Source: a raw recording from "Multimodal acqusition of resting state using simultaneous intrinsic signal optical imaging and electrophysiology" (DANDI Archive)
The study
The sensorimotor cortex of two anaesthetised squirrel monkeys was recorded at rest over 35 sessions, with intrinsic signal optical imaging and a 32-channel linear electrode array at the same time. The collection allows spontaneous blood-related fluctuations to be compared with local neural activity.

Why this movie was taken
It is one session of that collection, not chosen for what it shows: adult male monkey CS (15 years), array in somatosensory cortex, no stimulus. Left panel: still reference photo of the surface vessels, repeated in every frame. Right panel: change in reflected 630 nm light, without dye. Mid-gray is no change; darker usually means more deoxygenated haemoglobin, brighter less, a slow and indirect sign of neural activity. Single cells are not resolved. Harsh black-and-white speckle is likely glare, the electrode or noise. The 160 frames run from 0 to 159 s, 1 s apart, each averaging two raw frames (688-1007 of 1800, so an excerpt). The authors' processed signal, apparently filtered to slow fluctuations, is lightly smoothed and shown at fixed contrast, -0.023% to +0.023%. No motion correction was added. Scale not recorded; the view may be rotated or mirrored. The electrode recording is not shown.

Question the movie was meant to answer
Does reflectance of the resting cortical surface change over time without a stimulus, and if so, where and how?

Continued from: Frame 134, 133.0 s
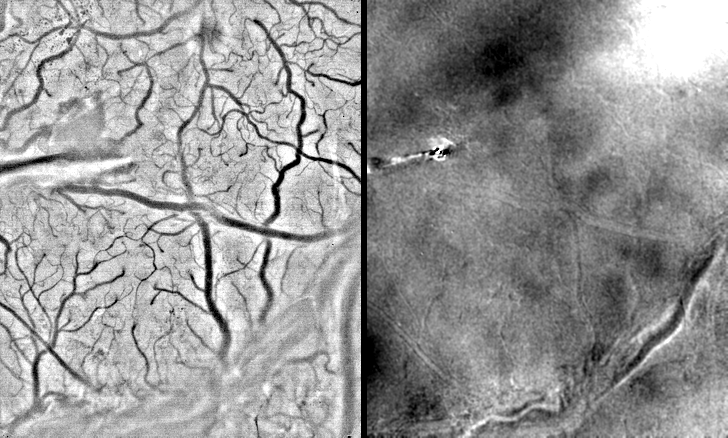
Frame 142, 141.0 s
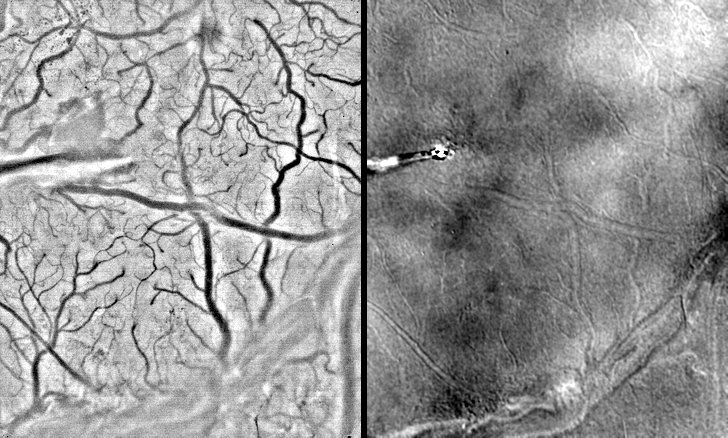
The cortex lets its distant opposed pair relax at different rates and builds a new imbalance below the electrode. The dark territory beyond the electrode has half cleared by 136 to 137 s and mostly by 139 s, while the far upper corner stays at its bright limit until about 138 s and then dims only slightly, still clearly bright at 141 s. This lag makes a simple exchange of blood between them less likely.

Below the electrode, a focus by the crossing vessel and a patch nearer the membrane emerge around 136 to 137 s and deepen in place to 140 to 141 s. Oxygen extraction probably outpaces inflow there, though rising blood volume could look similar. The pattern resembles the one at 45 to 51 s, only partly that at 104 s, and not that at 18 s, whose focus lay nearer the central vessel. One local territory may therefore return at irregular times, with neighbours darkening at others. Farther out, where the dark core recovered between the central and winding vessels, parenchyma overshoots to bright.

The patches beside the lower winding vessel peak near 136 s and vanish by 140 s while vessel outlines keep sharpening, so displacement explains them less well than I suggested.

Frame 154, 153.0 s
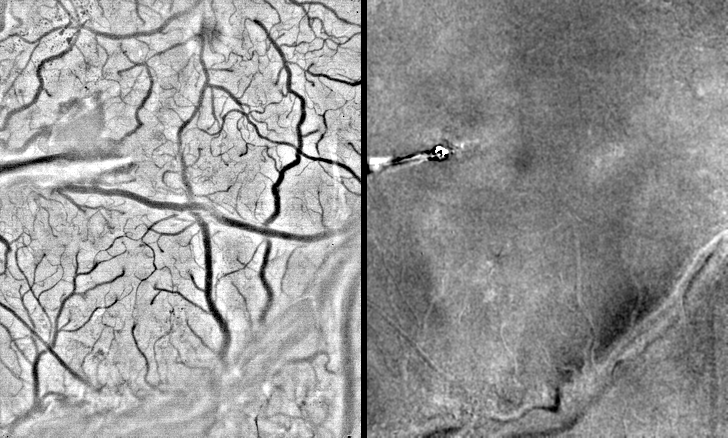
The cortex relaxes its broad imbalances towards baseline almost everywhere, after one last strong local swing. Between the upper central and winding vessels, parenchyma darkens in place from 143 s, peaks around 145 to 147 s and clears by 153 s, as if oxygen extraction briefly outran inflow; greater blood volume could look similar. The far upper corner holds its brightness until about 143 s, then fades and is near baseline by 148 s. Below the electrode, the dark area breaks up by 147 s and turns slightly bright, probably as inflow catches up.

The crossing vessel then darkens along its own course from 147 s, most strongly at 150 s, and is nearly invisible by 153 s. Unlike the paired outlines of the larger vessels earlier, but like the pial branches below the electrode near 51 s, this is a filled band, which fits deoxygenated blood draining from the parenchyma through a vein, or a wider vessel. The order of events alone cannot prove drainage.

Beside the membrane, tissue around the lower winding vessel dims from bright and abruptly darkens by 153 s. Deoxyhaemoglobin may be accumulating there, but the membrane's edges change too, so displacement may contribute.

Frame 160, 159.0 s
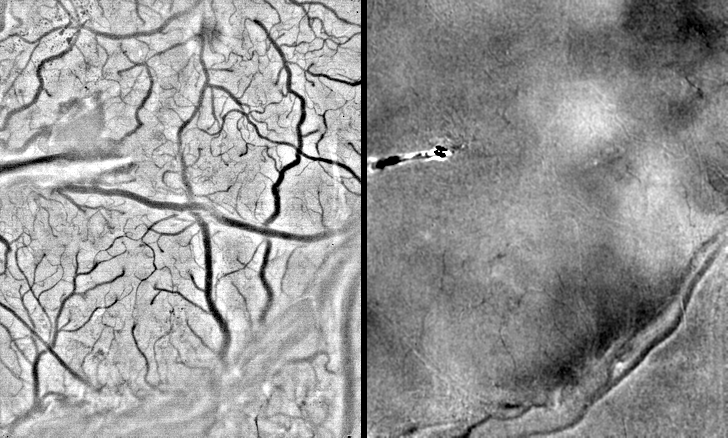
The cortex leaves its brief calm and builds new opposed domains that are still strengthening when this excerpt ends. Between the upper central and winding vessels, parenchyma that was dark at 145 to 147 s brightens in place from about 155 s, and a second bright area grows over and beyond the winding vessel above the crossing vessel. Oxygenated inflow probably overshoots demand there, though falling blood volume or filter rebound could contribute. A darker strip separates the two, while the far upper corner darkens rapidly from 156 to 157 s. The domains are regional, but their opposite signs do not exclude a systemic pulse, because the processing removes whatever the whole field shares.

Beside the membrane, the dark tissue deepens to about 155 to 156 s, then weakens as it spreads along the edge; displacement may contribute. A small focus between the electrode tip and the central vessel fades by 158 s.

Overall, the unstimulated cortex fluctuates in regional and irregular patches, some of which recur. Whether vasomotion or neuronal activity drives them needs the electrode recording.

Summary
The cortex balances oxygen use by neurons and glia against blood delivered by arterioles and capillaries and drained by veins. At 630 nm, parenchyma darkens when deoxyhaemoglobin or blood volume rises and brightens when either falls. Without a stimulus, this balance swung regionally. The patch beside the winding vessel was darkest at 11–14 s, nearly clear by 16 s and bright at 20–22 s, while that vessel's upper end darkened by 22 s and brightened by 33–34 s. Later dark domains arose below the electrode at 45–52 s, beside the winding vessel at 81–82 s and below the electrode again at 104–106 s. Between the central and winding vessels, tissue that was brightest at 118 s became the darkest core at 125–126 s and faded by 133 s. Most domains neared baseline at 153 s, then new opposed ones grew until 159 s. My early estimates of 0.04–0.1 Hz did not hold as one shared rhythm; almost all power in the processed signal lies between about 0.01 and 0.09 Hz. Vasomotion, neuronal activity, or both could drive the swings.

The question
Yes: reflectance of the resting surface changes over seconds to tens of seconds, mainly in broad parenchymal patches that strengthen, fade and sometimes reverse. The dark far upper corner and bright patch beside the winding vessel at 22 s, the weak pattern at 78 s, and the rearranged domains at 122 and 159 s show this. The movie answers whether and where clearly, but how only partly. The average over the whole field stays almost constant throughout, so a shared mean has apparently been removed. Any systemic pressure or lamp change is therefore invisible, and opposite phases are partly imposed; in fMRI such removal creates spurious negative correlations (PMC4923135). The confined shapes and separate timing of the patches are the better evidence for local change. Filtering shapes the timing, displacement contaminates vessel and membrane edges, and one wavelength cannot separate oxygenation from volume or show neuronal cause.

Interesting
1. Cortex below the electrode darkens in a similar pattern at 45–51 and 141 s; the areas dark near 18 and 105 s only partly overlap it, the 18 s focus lying nearer the central vessel. It may be a functional or vascular unit without a fixed clock. Confidence is low to moderate for recurrence, since smooth patterns can match by chance, and low for cause. Map correlations across all sessions, compare them with touch-evoked maps, and test against nearby electrode power using unfiltered data.

2. Between about 110 and 122 s, clearing progresses from the central vessel outward past the winding vessel. It could be a travelling vasomotor or neuronal change, or neighbouring beds in sequence; slow vasomotion ran as a travelling wave through surface arteries in anaesthetised rats (PMC12715225). Confidence is moderate for the order and low for propagation. Measure phase gradients after motion correction, and image arteriole diameter alongside several electrodes.

3. The crossing vessel darkens as a filled band at 147–151 s, after the parenchyma between the upper central and winding vessels peaks at 145–147 s. Pial branches below the electrode also darken at 49–53 s, together with the tissue around them. Venous drainage is possible, as is a change in calibre or movement. Confidence is low, because over the whole movie the crossing vessel follows that parenchyma only weakly. Identify the vessels by flow direction, then measure the lag with multiwavelength oximetry and speckle flow imaging.

